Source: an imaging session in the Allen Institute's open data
# Deep in the visual cortex of a running mouse, a few spots outdo a screen full of stripes

Half a millimetre below the surface of this mouse's primary visual cortex, the stimulus that kept average activity highest during running was the one with the least in it. About six small squares, flickering on an otherwise grey screen, held a fifth of the excitatory neurons on a high plateau for minutes. The plateau halved within seconds when the animal stopped running. Drifting stripes, photographs and a film each favoured a different selection of cells, and one more group was most active when the mouse sat still.

Which cells were active therefore depended on two things: the kind of scene, and whether the animal was moving. The passage of an hour mattered much less than either. All measurements below come from one session in one mouse. Results from other work and guesses about mechanism are marked as such.

## The cells and the experiment

The neurons lay 434 to 514 micrometres deep, which most likely places them in layer 5. This layer is known as a main output of the cortex. Its pyramidal cells combine input from the layers above, from the thalamus and from other cortical areas, and send the result to the midbrain, the striatum and the rest of the cortex. The recording does not say where any one cell projects.

The mouse, a male aged 160 days, made the slow calcium indicator GCaMP6s in its excitatory neurons. A two-photon microscope scanned six planes, 16 micrometres apart, six times a second, as part of the Allen Institute's V1 Deep Dive project. Many neurons appeared in several planes, so that 474 outlines came down to about 216 distinct cells. Most lay in one half of the field, the other half being dim.

A cell's "signal" here is its brightening above its own quiet level, as a percentage of its usual brightness, after removing the glow of the surrounding axons and dendrites, called neuropil. At this depth the background is large, so the percentages are small and serve only for comparison. The tissue began to respond about 70 milliseconds after a grating appeared.

The mouse was head-fixed, free to run, and had no task. It saw drifting gratings that either filled the screen or were confined to a small patch, light and dark spots that changed about three times a second, flashed photographs (a loop of 12 and a set of 118), a repeated two-minute film and five minutes of plain grey. It was a keen runner, moving for 51% of the time at a median of 42 cm/s, but it also took a 15-minute break in mid-session. Several stimuli were thus seen in both states.

## Each kind of scene recruits its own selection of cells

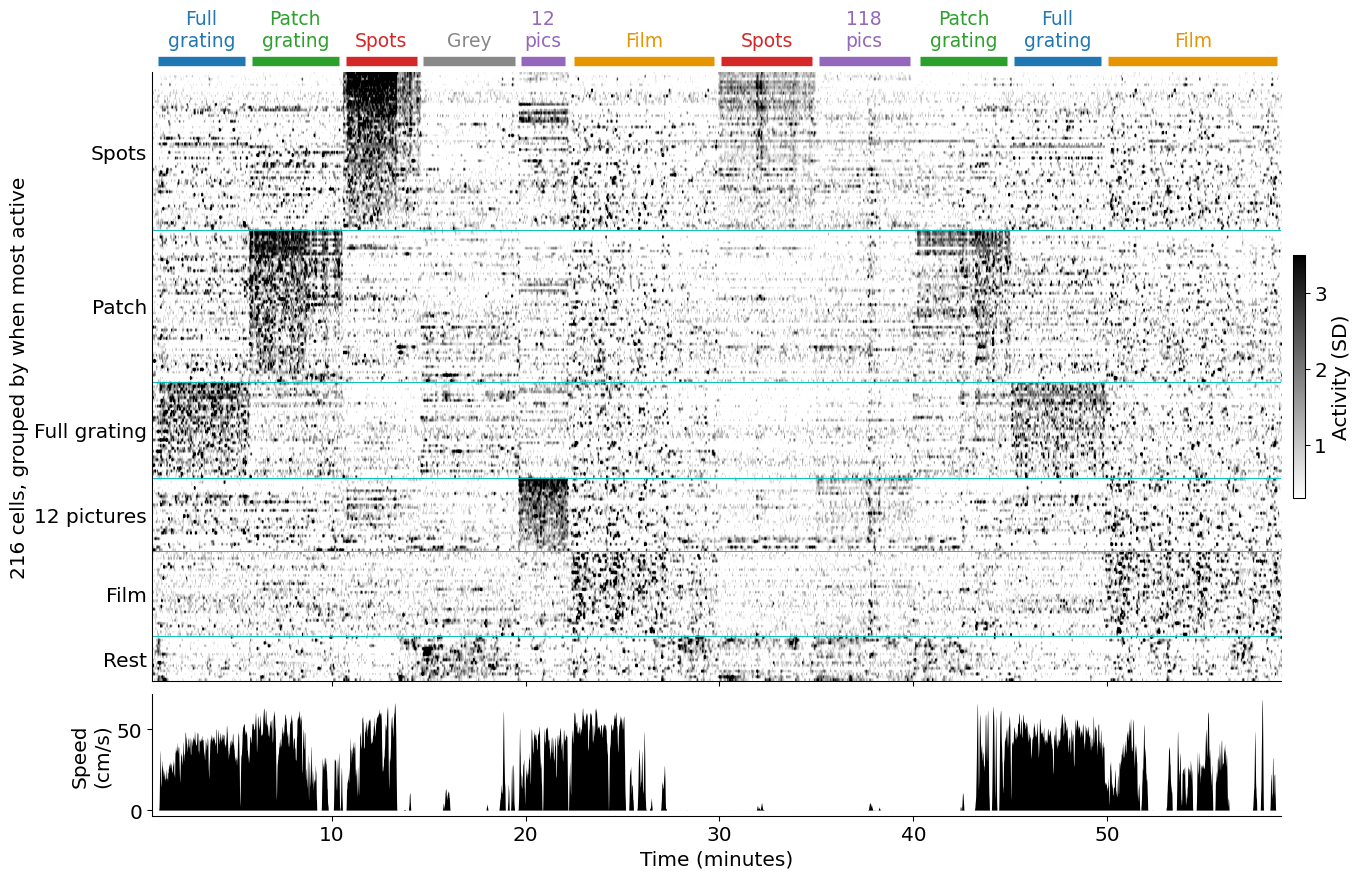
The figure shows every cell across the hour, grouped by when it was most active, with running speed below. Sorting alone would produce some blocks. What matters is that the same cells came back when the same kind of stimulus returned, about 20 to 45 minutes later.

During running, the cells' average activity levels correlated at 0.86 between the two blocks of full-screen gratings, at 0.89 between the two blocks of patch gratings and at 0.74 between the two blocks of film. Between different kinds of stimulus, the correlations ranged only from −0.10 to 0.22. A cell that was busy during full-screen gratings was barely more likely than any other to be busy when the same gratings were confined to a patch (0.14).

The selections were close to independent, and did not exclude each other. Forty cells were strongly active during spots and 30 during patches. Seven belonged to both sets, where chance predicts about six. This concerns average levels only: about 70% of cells gave some repeatable response to two or more kinds of stimulus.

Some cells favoured the patch and others the full screen. Half the cells, 108, distinguished among full-screen gratings, 60 distinguished among patch gratings, and 43 did both, where chance predicts 30. Of the 60, 31 lost more than half their response when their best grating filled the screen. This is the familiar surround suppression. But 69 of the 108 lost more than half when their best full-screen grating shrank to the patch. Some of those may pool over a wide area. For others the patch may simply have missed the receptive field, the part of the scene to which a cell responds.

A likely explanation is that each cell has several separate requirements, for size, position, fineness of detail and speed of change, and that neighbouring cells combine them differently. Each kind of scene then suits a different minority best.

## A fifth of the cells stay switched on by sparse spots

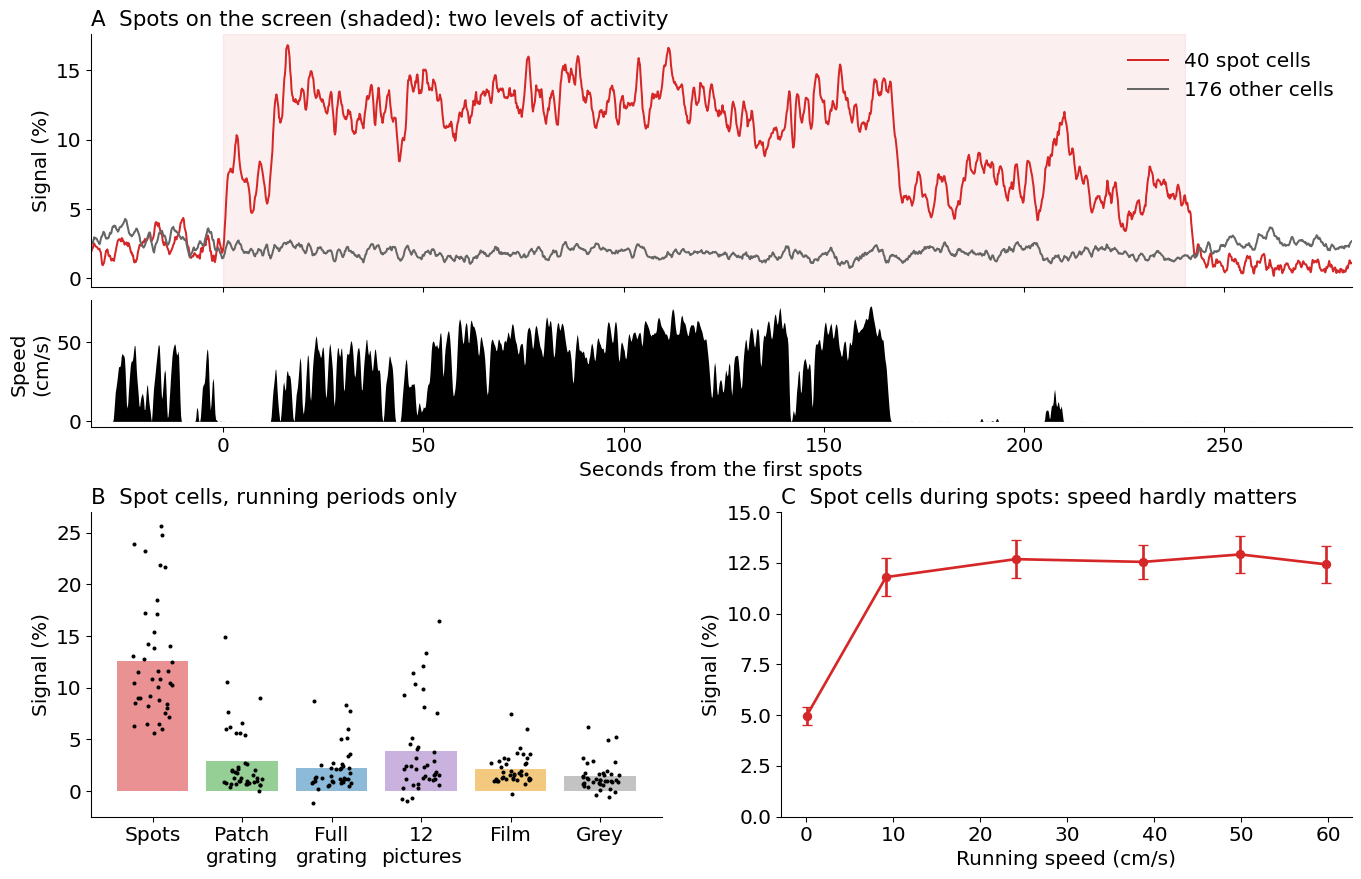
The spots covered about 5% of the stimulus area at any moment. Yet in the running mouse they raised the population's mean signal to 3.8%, against 3.2% for patch gratings, 2.7% for the 12 photographs, and 2.4% for both the film and full-screen gratings. On plain grey it was 1.9%. The grating figures include grey gaps between presentations. Without these, full-screen gratings stayed well behind, but patches came within half a point of the spots. In the still mouse, patches and spots tied.

The advantage came from a minority: the median cell was equally active during spots and full-screen gratings. Forty cells (19%), called spot cells here, rose more than five percentage points above their level on grey. They averaged 12.6% during spots, against 2.2% during full-screen gratings, 2.9% during patches and 2.1% during the film (panel B). Nearly all the running during spots came in one bout of two and a half minutes. Cells picked from half of that time gave 12.4% in the other half, so the gap is not a product of choosing them.

Flicker alone does not explain it, since photographs flashed at the same rate brought these cells to only about 4%. Nor does arousal alone: the gap remained when pupil size was matched. The cells were scattered across the field, with no clear clustering.

Most spot cells had ordinary, localised receptive fields. One could be mapped in 24 of the 40, compared with 13 of the other 176 cells, and a spot in the right place produced a brief extra rise. The surprise is how active they stayed between hits. After about 1.6 seconds with no spot on or beside its best location, such a cell still stood at 10%, against 16% after a run of hits and 1% on grey. The slow indicator and shifts of gaze account for an unknown share of this. It does suggest that the cells also receive a broad, steady drive from the sparse scene as a whole.

They were not blind to stripes. Seventeen of the 40 were tuned to particular full-screen gratings, and their best grating drove them to about 12%, as high as the spots did. What set the spots apart was that they kept these cells going continuously.

Other work, mostly in the upper layers, offers a mechanism. Inhibitory cells that contain somatostatin prefer large, high-contrast patterns. Another inhibitory class, VIP cells, which restrain the somatostatin cells, prefer small or faint ones (Dipoppa and colleagues, Neuron, 2018; Millman and colleagues, eLife, 2020). Sparse spots may thus supply excitation while recruiting little inhibition. This is a guess for layer 5, as no inhibitory cells were recorded here.

## Running acts as a switch on the visual response

During spots, the spot cells averaged 5.0% when the mouse was still and 12.6% when it ran. Their response above grey grew two- to threefold, the lower figure applying to cells picked at rest. The 30 patch-driven cells behaved similarly, rising from 4.6% to 9.5%.

Speed hardly mattered (panel C). Spot cells stood at 11.8% at 5 to 15 cm/s and at 12.4% above 55 cm/s, although the slow moments were mostly brief dips within fast bouts. At the end of the long run in panel A, their signal fell from 14% to 5.4% within three seconds, while the pupil had lost only about a fifth of its area. The eye also jumped at that moment, but running and rest differed just as much when gaze was matched.

Some twenty minutes later, a short spell of shuffling at an average of 2 cm/s doubled their signal again, though the pupil nearly doubled in area too. The pattern across the population then resembled that of the earlier fast run (correlation 0.84). It largely did so at rest as well (about 0.7), so movement mainly amplified cells that were already responding.

Running without a stimulus did little. On grey, the spot cells moved only from 1.0% to 1.5%, and the population mean did not rise at all, though this rests on just 41 seconds of fairly slow running. Movement of the brain under the microscope is an unlikely cause of an effect so dependent on what the screen showed. The switch was not the whole story, however. In the motionless mouse, spot cells ranged from 4.2% with the smallest pupils to 7.1% with the largest. This is partly a difference between the two blocks of spots, but a graded effect of arousal may lie beneath the switch.

This fits a known pathway. Acetylcholine-releasing axons in visual cortex signal whether a mouse is moving better than how fast. Stimulating them does not drive cortical cells by itself, but enlarges the responses of layer 5 cells to their inputs (Yogesh and Keller, eLife, 2024). Acetylcholine is therefore a good candidate for the switch, though it was not measured.

## A small group of cells prefers rest

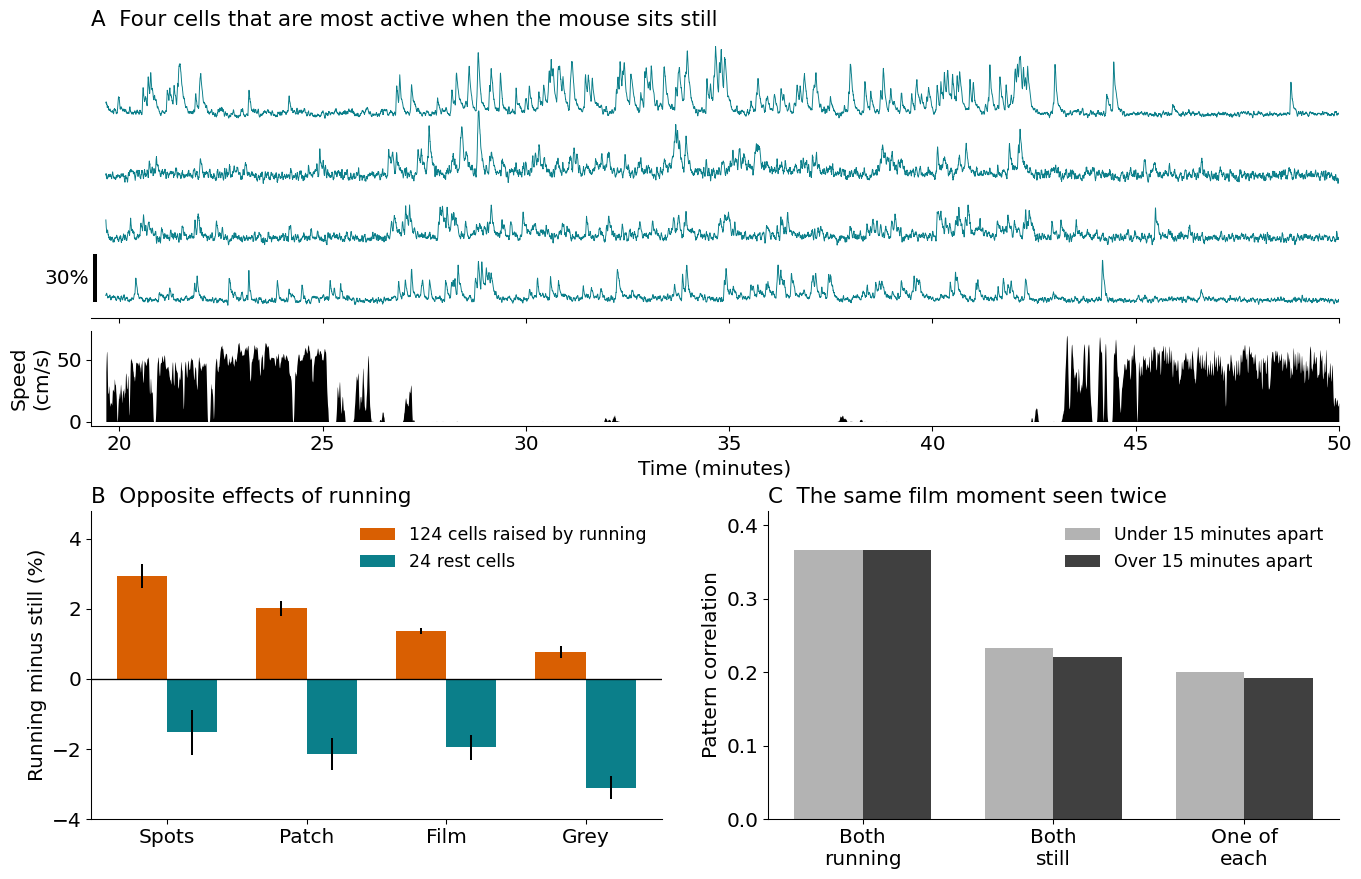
With the kind of stimulus held constant, running raised the activity of 124 cells (57%) and lowered that of 24 (11%). The clearest of these rest cells produced large calcium transients throughout the mid-session break, under four different stimuli, and fell nearly silent when running resumed (panel A). The group made 1.0 large transient per minute at rest and 0.45 during running. Cells favoured by running did the reverse, with 0.3 and 1.2.

On a grey screen, in the still mouse, rest cells were about three times as active as the remaining cells (4.8% against 1.5%). Their fall during running offsets the small rise in the cells favoured by running (panel B). The unchanged population mean on grey thus hides a change in which cells are active.

The preference mostly carried across stimuli. Of 23 cells picked because running lowered them during the film, 21 were also lowered during patches and 20 on grey, though only 14 during spots. Rest cells were also less tied to vision. Only 11 of the 24 followed the film reliably, compared with 111 of the 124, although the two groups had equally clear signals. The size of the group is uncertain. It halves if 30% less neuropil glow is removed, and one member looked more like a shift of focus than like firing.

At rest the neuropil itself pulsed. Its fluctuations at 0.5 to 2 cycles per second were about three times as large as during running on grey, and they grew as the pupil shrank. One guess is that rest cells are bursting neurons carried by these internally generated waves, which arousal suppresses. Another is that running inhibits them directly. The session cannot separate the two.

## The film is represented more faithfully during running

The film, which also ran the longest, reached more cells than any other stimulus: 176 (81%) responded at repeatable moments. When the same half-second was seen twice during running, the two population patterns correlated at 0.37. The figure was 0.23 for two viewings at rest and 0.20 for one of each (panel C above). A single half-second of activity identified the place in the film to within a second 81% of the time during running and 65% at rest. Chance is about 2%.

The eyes shifted when the mouse ran, but viewings with closely matched gaze showed the same gap (0.39 against 0.23). Elapsed time had almost no effect. Two running viewings were just as alike when more than 15 minutes apart as when closer together, at 0.37 in both cases.

The simplest account is that larger visual responses stand further above both ongoing activity and measurement noise. The result also agrees with evidence that changes in behaviour contribute to what looks like drift in the visual code (Sadeh and Clopath, eLife, 2022).

## Preferences hold across the session, with little fatigue

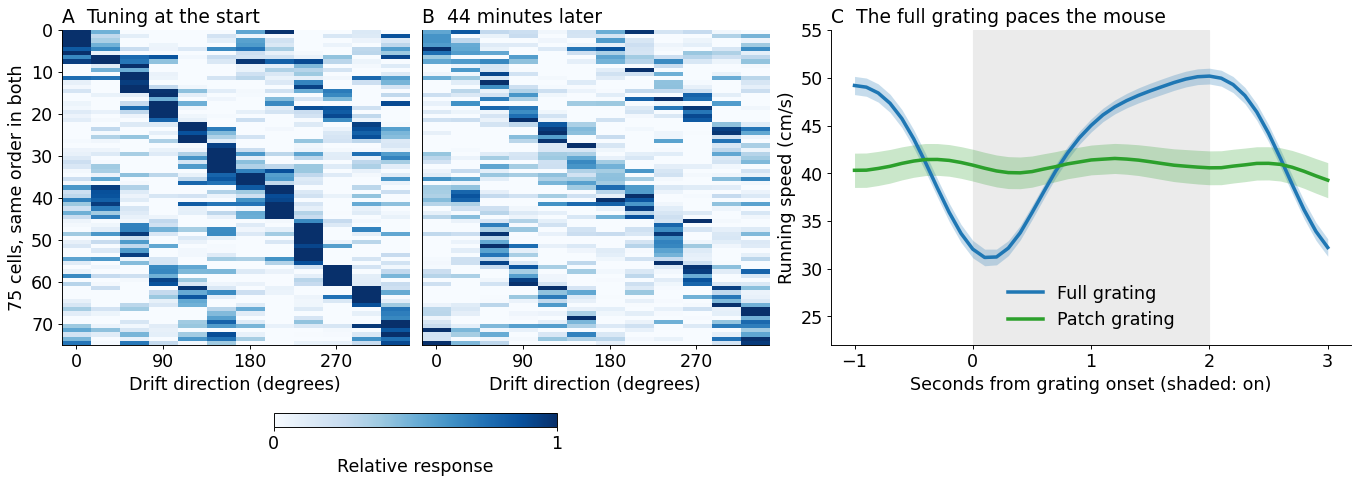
The two blocks of full-screen gratings came 44 minutes apart, and the mouse ran through nearly all of both. Of 75 cells tuned in the first block, 56 kept the same preferred orientation and 68 stayed within 30 degrees (panels A and B). Ninety-one percent still favoured the same one of the two stripe widths. Tuning curves were as similar across the gap as within a block (0.47 against 0.48, for equal numbers of trials).

Direction was a weaker property than orientation. Sixteen of the 75 swapped to the opposite direction, which is unsurprising because most cells answered both. Only 19 of the 108 tuned cells favoured one direction by more than three to one. Stable orientation presumably reflects fixed wiring, while a near tie between two directions is easily tipped by noise.

Responses did shrink over the session, by 15% for the best grating and by about 10% for the film during running. The whole image also dimmed slightly, so this need not be neural adaptation.

Over seconds and minutes there was little sign of tiring. In 94 of the 108 tuned cells the signal was higher at the end of a two-second grating than midway, although the slow indicator would hide a fast decline in firing. The spot plateau began at 12.6% and was still at 12.1% in the fifth half-minute of running.

The one sharp drop came when the loop of 12 photographs began after five minutes of grey. The 67 picture-selective cells gave 8.5% to their best picture on the first pass and 3.5% over the next ten. But on that first pass the mouse also broke from a standstill into a 60 cm/s sprint and its pupil doubled in area, so the burst may reflect arousal as much as rested synapses. Some later passes reached nearly 7%, and the last ten of the 40 averaged 5.0%, with the mouse running faster than in the early ones.

## Few cells respond to nothing

Only 14 cells (6%) showed no response locked to any grating, spot, picture or film moment, or 21 by a stricter standard. Without the film, another 32 would have seemed unresponsive.

Even the 14 are doubtful as a class. Eleven were among the third of cells with the weakest signals, and none was among the strongest third. Ten still changed their average level between grey and at least one kind of stimulus, and three were rest cells. Apparent unresponsiveness here probably reflects faint signals and a limited choice of stimuli. Neurons that never fire would largely have escaped detection, so this is a statement about active cells only.

## The stripes also pace the legs

Unexpectedly, full-screen gratings paced the mouse. It accelerated from about 31 to 50 cm/s during each two-second grating and slowed again in the one-second gap (panel C of the last figure). Speed rose on 170 of 179 running trials, in both blocks, with no clear dependence on the direction of drift. On eight trials left blank, the average gain was only 3 cm/s. Patch gratings on the same schedule changed speed by less than 1 cm/s. Average running speed was about 42 cm/s under full-screen gratings, patches and spots alike, so the gaps may have braked the mouse as much as the stripes spurred it.

The cells' tuning was not a by-product of this, since as many remained tuned once speed was accounted for. Wide-field motion may act on running through midbrain circuits, with or without help from layer 5, but that is speculation. What the session does show is that vision and movement were coupled in both directions in this animal. These deep cells answered the screen more strongly during running, and the screen, when it was full of motion, set the rhythm of running.

